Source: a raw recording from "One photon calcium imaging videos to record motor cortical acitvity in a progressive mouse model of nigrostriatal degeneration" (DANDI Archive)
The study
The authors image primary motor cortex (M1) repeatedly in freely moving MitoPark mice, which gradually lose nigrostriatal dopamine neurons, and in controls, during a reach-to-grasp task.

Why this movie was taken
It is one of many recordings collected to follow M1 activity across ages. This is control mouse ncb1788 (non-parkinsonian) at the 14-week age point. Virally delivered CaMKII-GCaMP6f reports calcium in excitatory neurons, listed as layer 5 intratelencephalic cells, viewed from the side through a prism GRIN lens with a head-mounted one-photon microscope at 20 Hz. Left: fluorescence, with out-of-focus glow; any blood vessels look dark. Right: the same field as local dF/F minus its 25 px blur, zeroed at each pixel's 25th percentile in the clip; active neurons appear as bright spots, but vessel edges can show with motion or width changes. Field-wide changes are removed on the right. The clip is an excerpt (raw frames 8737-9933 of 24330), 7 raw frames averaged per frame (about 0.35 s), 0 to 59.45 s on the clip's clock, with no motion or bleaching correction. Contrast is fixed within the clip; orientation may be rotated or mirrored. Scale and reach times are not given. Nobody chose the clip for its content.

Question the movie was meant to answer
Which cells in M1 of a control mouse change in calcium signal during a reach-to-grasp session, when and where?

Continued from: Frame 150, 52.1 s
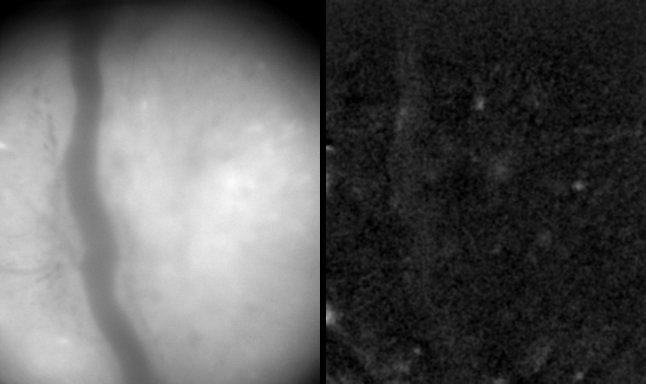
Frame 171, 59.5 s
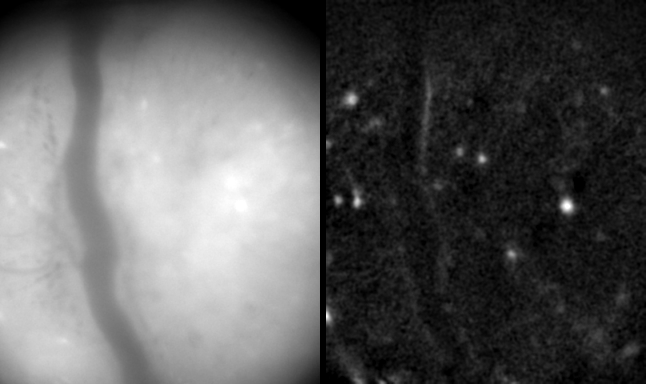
Firing rebuilds from a few far-side neurons into a sparse group spanning both sides of the vessel, partly from cells that fired together before. One far-side cell dominates at 53.2 s; by 54.6 s it is weaker, with close neighbours active around it. An adjoining neuron takes over from 56.0 s, peaks at 57.0 s and is still bright at 59.5 s, when it shows in the raw fluorescence, so it probably bursts repeatedly. The dark spot beside it is the long-run neuron silent again; its raw level is no lower than in earlier silences, so the bright neighbour's glow mainly deepens the hole.

From 57.0 s, recruitment widens. A far-side cell by the vessel holds until 58.1 s, then nearly fades as a pair farther out strengthens. On the near side, the cell that peaked at 34.6 s switches on again by 56.7 s, peaks at 57.4 s and weakens while a neighbour brightens, its streak possibly a dendrite; an upper cell, at or beside the one active at 32 to 35 s, is on by 59.5 s. The vessel-side cell was also active around 34 to 35 s, so part of that combination has returned.

These compact signals outlast changes in the vessel-wall signal, so motion does not explain them. A cell at the near-side border stays bright from 53.5 s, far above what earlier shifts produced there, so it is probably firing as well. Without reach times, the clip shows sparse ensembles that partly recur, not their link to reaching.

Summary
Neurons listed as layer 5 intratelencephalic cells in this control mouse's M1 fire in sparse, changing combinations, about eight detectable cells at a time. Each burst admits calcium, which GCaMP6f reports as a rise that typically halves in about 1 s here, while most cells stay quiet. Activity began with about a dozen scattered neurons (0 s), thinned to a few cells at 9.4 s, and returned with a partly new set by 10.5 s. A broad, staggered recruitment spread through the far-side tissue from 18.2 to 19.2 s, and by 20.3 s one strong cell remained. Many neurons recur. One far-side neuron was active at 6 to 8, 10 to 18 and 21 to 32 s, and weakly near 46 and 50 s. Two near-side neurons dominated from 32.2 s and began to fall together with a far-side group after about 34.6 s; the population was quietest near 38.5 s. An outer far-side neuron that fired at 19 s fired again at 43 s with the same round companion. From 56 to 59.5 s a mixed group included cells of the 32 to 35 s episode. The brain shifted repeatedly by at most about an eighth of a cell's width, most strongly at 19.6 and 43.7 s, then 37.8 and 30.8 s.

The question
The movie answers this partly. It shows which cells change, where and when: compact neurons on both sides of the vessel, in partly recurring groups, some for a second or two and others for several seconds. The clearest evidence is the outer far-side neuron at 19.2 and 43.0 s, the far-side neuron of the long runs at 22 to 31 s, the two near-side neurons at 32.5 to 35.3 s, and the mixed group at 57.4 s. It does not show which changes belong to reaching, because reach times are missing. Two nearly identical brain excursions suggest that one movement was repeated, but they cannot say which movement. Frames with strong vessel-wall signal leave faint spots uncertain, and glow limits assigning signals to individual cells.

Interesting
1. The outer far-side neuron and a round mid-field cell are clearly active only twice, peaking at about 19.2 and 43.0 s, and about 0.35 s after each peak the brain makes almost the same excursion. A small ensemble may precede one repeated movement, such as a reach. I am fairly confident that the pattern and displacement recur, but not of their link, since there are only two cases. Aligning every such displacement in the full session to video and reach times would test it.

2. One far-side neuron was elevated for over a third of the minute, in runs of up to 11 s, and looked like a dark hole when silent. Sustained drive or different excitability could do this. I am confident of the long elevations, less so of the firing pattern: calcium falls slowly in most cells here, so a long tail need not mean continued firing. Spike inference over the full session, with cell-attached calibration, would test this.

3. Close neighbours often fire at different times, as beside the vessel on the near side at 6.3 and 10.5 s and in the far-side tissue at 8.0 and 54.6 s. Differently timed input or local inhibition could do this, but chance or signal mixing might too. My confidence is low to moderate. Motion-corrected source extraction, shuffled controls and two-photon imaging with interneuron silencing would separate these.

